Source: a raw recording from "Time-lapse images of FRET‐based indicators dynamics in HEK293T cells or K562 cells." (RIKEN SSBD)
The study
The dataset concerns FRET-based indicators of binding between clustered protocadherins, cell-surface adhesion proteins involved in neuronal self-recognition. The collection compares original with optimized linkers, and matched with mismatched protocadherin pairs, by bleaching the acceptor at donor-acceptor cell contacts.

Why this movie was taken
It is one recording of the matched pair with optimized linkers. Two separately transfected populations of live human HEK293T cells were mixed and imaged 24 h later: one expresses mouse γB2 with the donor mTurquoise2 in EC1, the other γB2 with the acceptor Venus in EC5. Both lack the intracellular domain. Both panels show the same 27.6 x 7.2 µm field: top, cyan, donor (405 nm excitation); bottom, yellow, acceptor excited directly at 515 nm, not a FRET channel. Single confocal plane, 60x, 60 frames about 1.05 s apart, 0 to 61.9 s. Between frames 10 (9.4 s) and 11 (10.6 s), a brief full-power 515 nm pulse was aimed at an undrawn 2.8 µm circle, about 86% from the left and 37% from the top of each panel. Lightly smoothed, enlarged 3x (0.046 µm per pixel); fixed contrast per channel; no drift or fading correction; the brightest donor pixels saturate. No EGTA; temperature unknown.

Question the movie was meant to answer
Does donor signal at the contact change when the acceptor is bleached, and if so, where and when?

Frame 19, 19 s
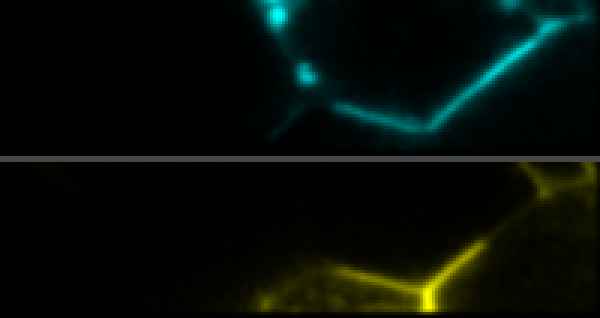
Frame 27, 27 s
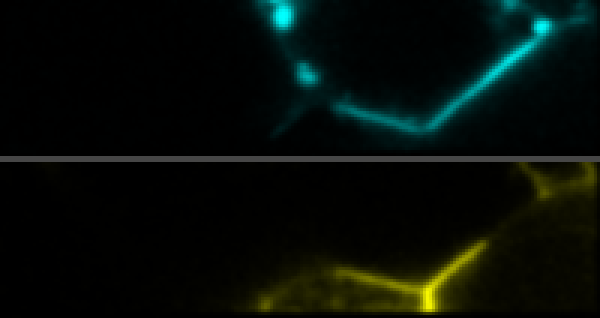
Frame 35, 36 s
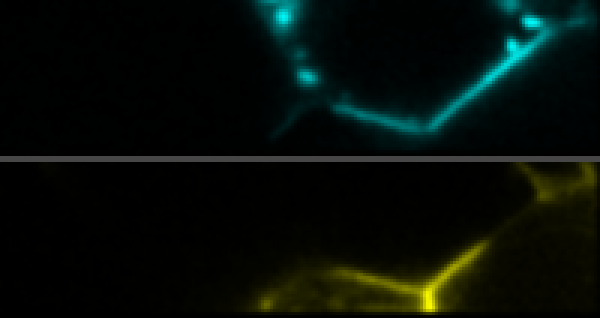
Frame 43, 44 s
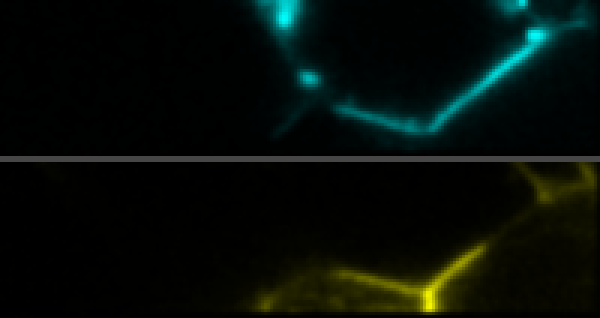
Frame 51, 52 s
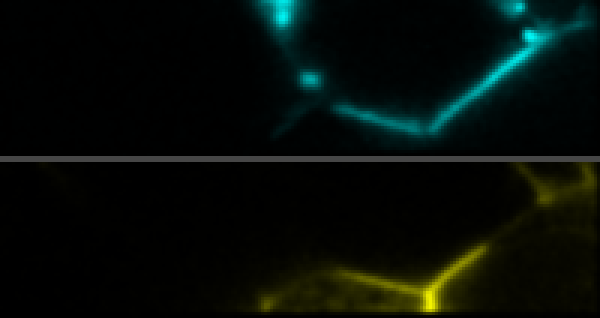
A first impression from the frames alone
A donor carrier appears to merge with the adhesive contact and spread along it. Seen: a spot faint at about 30 s reaches the contact by 36 s and sinks in by 37 s. It then becomes a streak that lengthens from about 0.7 to 1.3 µm and is gone by 44 s, with its extra signal roughly constant from 37 to 41 s. Inference: this fits fusion followed by lateral spread, straight into a contact where acceptor barely moves. New donor may therefore be mobile before partners capture it. A carrier flattening or sliding along the membrane is still possible.

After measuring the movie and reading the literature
Donor spot meets contact; fusion not proven
In one event, a bright spot of adhesion protein inside a cell reached its contact with the neighbour, slid along it for a few seconds, then stretched and faded; it may have emptied into the membrane, but another spot in the same movie stretched similarly and then became compact again.

One event in one movie was tested. The tests that would settle it (pH-sensitive γB2, fast volume imaging, repeats) cannot be run here, and 0 of 5 other movies gave a clear second case.

The spot is real. It enters view from the donor cell at frames 29-33, carries no detectable acceptor and reaches the contact at frame 36. The rest differs from the first description. In frames 37-39 it slides along the contact with essentially unchanged length (sigma 0.27-0.28 µm). Its whole signal had already fallen by about half on arrival. Saturation explains only about 10-24% in a simulation, so some material probably left the plane, or was released, before any lengthening. The claimed constant signal is true only of a strip around the contact.

Lengthening does follow, at frames 40-41, and is robust at frame 40: 0.40-0.59 µm under six baselines. By frame 42-43 the signal is within noise. A delayed spread-with-loss model fits slightly better than a fading spot, but its diffusion coefficient is unstable. Whether the signal also moved onto the contact line depends on the baseline, so I do not use it.

Two observations show why this does not prove fusion. In this same movie, the first donor spot lengthens along the upper arm at frame 17 (0.42-0.66 µm) and is compact again by frame 21 under four baselines; identity through the faint frame 18 is inferred. In another movie, a spot away from any contact doubles in width in one frame with conserved signal, as defocus would give. That blur is round, while frame 40 is elongated, which speaks against defocus alone and for stretching or spread.

The contact kept no local extra donor: the bleached-side stretch rose 3.6%, the unbleached one 4.3%. The drift is large enough to hide a widely spread deposit. The images are a single smoothed plane: processing cannot create the approach or the stretch, but the plane limit can create the disappearance.

The source paper, where read, reports FRET and not carriers. Carrier fusion with lateral spread of cargo is established for other proteins, and mobile cadherin within junctions is known. A proven event would extend known biology to this protein.

Judgement: a carrier meeting and sliding beside the contact is likely (about 90%); how it ends is untested, with fusion about 22%. That new donor is mobile before capture is not established.

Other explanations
1) Fusion then lateral spread (about 22%). For: late lengthening robust to baseline; spot signal conserved f39->f40 (24.8->25.8); no re-formed spot; delayed-diffusion-with-loss fits slightly better (chi2 92, 7 parameters; onset frame 39.8; D about 0.2 µm²/s) than a fading fixed-width spot (108, 12 parameters). Against: 2 informative frames; D is 2.5 without the loss term; spread starting on arrival fits badly (266); about half the signal is lost on arrival, before any lengthening; no local deposit; moving onto the ridge depends on the baseline (w at f40-41: +0.23/+0.05 main, but +0.28/+0.23 and +0.29/+0.26 with post-event baselines, +0.05/-0.15 with a pre-event one), so it is withdrawn as evidence for fusion.
2) Stretching or tubulating along the membrane without fusion (about 45%). For: reversible stretch of the first spot. Against: this spot was not seen to re-form.
3) Leaving focus alone (about 30%). For: entry through focus; loss on arrival; wide pinhole (300 µm); one-frame blur with conserved signal in another movie. Against: that blur is near round (0.49 x 0.44), whereas frame 40 is elongated (0.40-0.59 along, 0.20-0.35 across).
4) Unquenching or light-pulse effect (<2%): pulse 25 s earlier; discrete donor-only object.
5) Display, saturation or drift creating it (<2%): the spot is seen away from the contact.

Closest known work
Nearest opened: PMC5525284 (passages read): TIRF imaging of single carriers fusing, modelled as release plus lateral diffusion of transferrin receptor and Langerin. Same kind of event and the proper test; differs in using a pH-sensitive probe for TfR, TIRF, and not a protocadherin or a cell contact. PMC8593154 (opened): source; same constructs and cells, reports FRET, not carriers. PMC4660814 (opened): clustered protocadherins prominently traffic to endolysosomes, with multivesicular bodies and tubules for γA3, through a cytoplasmic motif; our construct lacks the cytoplasmic domain. PMC4728362 (opened): E-cadherin in junctions has mobile and immobile, adhesive and non-adhesive populations, and tail-less mutants recover fast; different cadherin, FRAP. PMC4792928 and PMC9083120 (abstracts only): delivery of new E-cadherin; diffusion then trapping of neuroligin-1. Left as new: only the possible sight of one γB2ΔICD carrier meeting a live contact; fusion itself is unproven. No paper showing that was found, within open PMC titles and abstracts.

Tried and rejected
1D fits suggested widening at frame 37; the 2D fit with noise bootstrap shows a steady width in f37-39. My earlier arguments dropped after checking: that the spot moves onto the ridge at f40-41 (baseline dependent), that saturation might explain the halving on arrival (simulation gives 10-24%), and the first spot's frame-18 width of 0.68 µm with near-constant volume (baseline dependent). A first fit of the other movie's spot locked on a neighbouring object in several frames and was redone in a tighter box; its frames 18-19 remain unreliable. Retained donor was undecidable. The spot at the top edge at frame 41 is not the same object: about 2.8 µm away while the streak is present (inference). Source data are lightly smoothed, enlarged 3x and contrast-clipped; a single plane, not a projection or average. Smoothing sets minimum widths but cannot make a moving spot or a one-frame stretch; the single plane can make disappearance.

